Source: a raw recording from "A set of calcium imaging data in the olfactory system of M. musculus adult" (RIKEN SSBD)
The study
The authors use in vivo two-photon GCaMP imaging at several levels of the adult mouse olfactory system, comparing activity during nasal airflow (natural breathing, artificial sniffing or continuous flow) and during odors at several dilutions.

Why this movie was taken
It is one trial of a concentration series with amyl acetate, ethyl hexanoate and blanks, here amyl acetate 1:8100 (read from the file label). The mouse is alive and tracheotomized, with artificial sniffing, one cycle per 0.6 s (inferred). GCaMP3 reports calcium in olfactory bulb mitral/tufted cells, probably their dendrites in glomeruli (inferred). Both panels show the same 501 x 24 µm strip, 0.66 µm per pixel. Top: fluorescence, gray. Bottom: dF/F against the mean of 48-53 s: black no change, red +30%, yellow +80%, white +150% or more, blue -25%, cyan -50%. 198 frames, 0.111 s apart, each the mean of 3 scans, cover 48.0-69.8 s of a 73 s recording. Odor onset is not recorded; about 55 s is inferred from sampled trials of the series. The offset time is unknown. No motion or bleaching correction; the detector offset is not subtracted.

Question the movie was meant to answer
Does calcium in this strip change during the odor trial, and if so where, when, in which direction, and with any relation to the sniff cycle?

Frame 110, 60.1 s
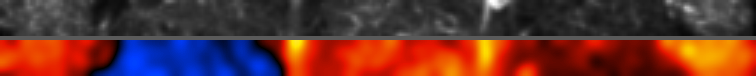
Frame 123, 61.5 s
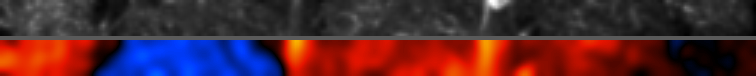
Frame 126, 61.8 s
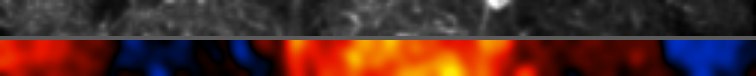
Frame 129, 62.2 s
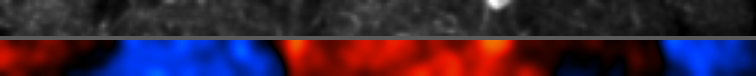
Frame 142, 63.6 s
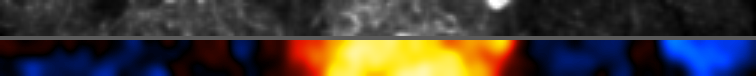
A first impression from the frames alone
A staggered switch between two activity patterns, with an offset order different from the onset order. Seen: the far end reaches its mean by 61.5 s and goes negative by 61.6 s; mid-strip and tuft pulse up together at 61.8 s; near-end dendrites and thin processes fade over 62.2-62.9 s. At onset, mid-strip rose first, then far end, then near-end and tuft. From 57 to 61 s, near end, far end and thin processes are high while mid-strip is low; after 62.9 s only mid-strip and its adjoining soma are strongly high. Inference: this resembles competition between groups of glomeruli, with mid-strip released when its rivals lose drive. Independent offset kinetics could give the same picture.

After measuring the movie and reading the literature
One glomerulus-sized patch re-ignites when odor stops
In one of one amyl acetate trials, a patch of smell-processing dendrites in a mouse flared at odor onset, dimmed during the odor and lit up again for about seven seconds after the odor appears to have stopped, while neighboring patches switched off; why it did so is untested.

What could not be tested comes first: there is one amyl acetate trial, no odor trace, and no silencing or pharmacology. The pattern is seen; its cause is not tested.

At onset mid-strip responds first (55.08 s), then far end, near end, tuft and right area (55.30-55.86 s). At offset the far end falls first (61.33 s), the tuft recovers (61.63 s), right and near fade (61.99, 62.15 s), and mid-strip reaches half its new level last (62.89 s). All 42 of 42 mid-strip tiles end well above their odor plateau (38). Neighbors move in opposite directions, drift is negligible and the blank's mid-strip is flat (14, 38), so bleaching, motion or display scaling cannot produce this. Three-scan averaging limits one-frame onset differences, and the short excerpt hides how long the re-ignition lasts.

One correction: mid-strip pulses with every sniff during odor, so its 61.8 s pulse is mostly ordinary. Its peaks climb gradually, 0.86, 0.98, 1.06, 1.55, to about 2.75 (34, 38).

It does not generalize to ethyl hexanoate: a region-wide rise above the odor plateau occurs in 0 of 3 trials. There mid-strip falls to about baseline, then rises modestly, in 3 of 3 (38). Staggered offset occurs in 3 of 3 (13).

Competition between glomeruli remains open. For it, mid-strip's sniff peak rises slightly in 4 of 4 odor trials just as a neighbor drops (38). Against it, the neighbor differs between odors, the lag to mid-strip's later rise varies from 0.9 to 2.9 s (13), and sniff-to-sniff correlations have mixed signs (25). A shared valve change would also give the coincidence.

I lean, at about 40%, toward a sensitive glomerulus with a non-monotonic response that dims as amyl acetate reaches plateau and brightens as it clears. Its re-ignition uses its onset pixels (r = 0.93; 14), and its sniff phase, over 100 ms early during odor, slides back (24), although the last values lie within blank scatter for that patch. Against this, simple washout does not predict the dip to baseline after ethyl hexanoate, its ethyl hexanoate onset peak simply grows with concentration (38), and the post-odor plateau is long. Release from adaptation or block (25%) and from lateral inhibition (25%) are serious rivals and may overlap with it.

Non-monotonic glomeruli (PMC11908152; 21, 28), OFF cells for isoamyl acetate (PMC3578271; 29) and decrement-sensitive cells (PMC6397952; 22) are in print. What is left is one trial in which the same glomerular neuropil is ON, dimmed, then re-ignited; I found no such case in the passages read, but could not read the source paper.

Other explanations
1. Release from adaptation or depolarization block in mid's own input, about 25%. For: decline from +2.8 to +0.6, same pixels afterwards. Against: pre-odor activity in mid is small (amplitude about 0.06), so a plateau above +2 still needs a drive.
2. Release from lateral inhibition by areas in or outside the strip (first reader's idea), about 25%. For: in 4 of 4 odor trials mid's sniff peak rises slightly (0.86 to 0.98; 1.10 to 1.14; 0.73 to 0.81; 0.87 to 0.98) in the same sniff in which a neighbor drops: far in amyl acetate, right in 3 of 3 ethyl hexanoate trials (38). I had understated this. Against: the dropping neighbor is not the same one; in ethyl hexanoate near is suppressed and far at or below baseline before offset, yet mid still rises late; mid's half-rise follows right's half-fall by 2.2-2.9 s there but 0.9 s here (13). Ethyl hexanoate is not a clean refutation, since mid may lose its own drive there. Sniff-to-sniff correlations in the amyl acetate odor period are +0.86 near, +0.87 right, -0.17 far; right is negative (-0.55, -0.89) in 2 of 3 ethyl hexanoate trials and +0.70 in the third; 7 sniffs each (25). A common odor-valve change explains the coincidence as well.
3. Intrinsic or network OFF rebound, about 7%. For: undershoot then late rise in 3 of 3 ethyl hexanoate trials, larger at higher concentration (0.25, 0.35, 0.54; 38). Against: a plateau over 5 s is long.
4. Airflow, valve, motion, bleaching or processing artefact, about 3%. Blank steps are about 0.1 in near and tuft and 0.24 in far; mid stays at 0.01-0.03 (13, 38).
Accounts 1, 2 and the leading one overlap: the published non-monotonic model itself needs inhibition between glomeruli (21).

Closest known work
Nearest: PMC11908152 (passages opened, 21, 28): nearly half of mitral/tufted glomeruli in awake mice increase then decrease with concentration, especially sensitive ones; its model needs inhibition between glomeruli. Same: a strongly driven glomerulus held weak. Differs: separate concentrations; no offset re-ignition in passages read; its authors say the decrease is not rapid adaptation, whereas here the signal decays within the trial.
PMC3578271 (passages opened, 29): juxtaglomerular cells with transient OFF responses to isoamyl acetate tracking stimulus duration. Differs: transient, other cells.
PMC6397952 (passages opened, 22): mitral/tufted cells signalling concentration decrements per sniff. Differs: spikes, sniff scale.
PMC8059884 (passages opened, 23): diverse glomerular glutamate time courses, little evidence for lateral suppression of mitral/tufted cells. Differs: no such offset switch in passages read.
PMC8127944 (passages opened, 32): cites inhibition-induced rebound in tufted cells.
PMC5719977, PMC4219419, PMC3027679, PMC6597857: opened, no relevant offset result in searched passages (33, 35-37).
PMC6666444 (peripheral adaptation at high concentration) and PMC8474653: not in the open collection (30, 31).
Left as new, from what I could read: ON then sustained re-ignition of the same glomerular neuropil, in one trial.

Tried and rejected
Drift, saturation and ROI placement as causes (1, 14, 34): rejected. Blank as source of the switch (8, 13, 38): only small steps, 0 of 42 mid tiles. Mid ignition at 61.8 s: mostly the normal sniff pulse (11, 34, 38). Sniff-averaged correlations as a competition test (25): mixed signs, 7-11 sniffs per window, undecided. Blank step fits for mid, near and right are at or close to the null and not used. My first judgement that ethyl hexanoate argues clearly against competition: withdrawn after a check. Opening Mouse1_15 for another amyl acetate dose: refused (18).

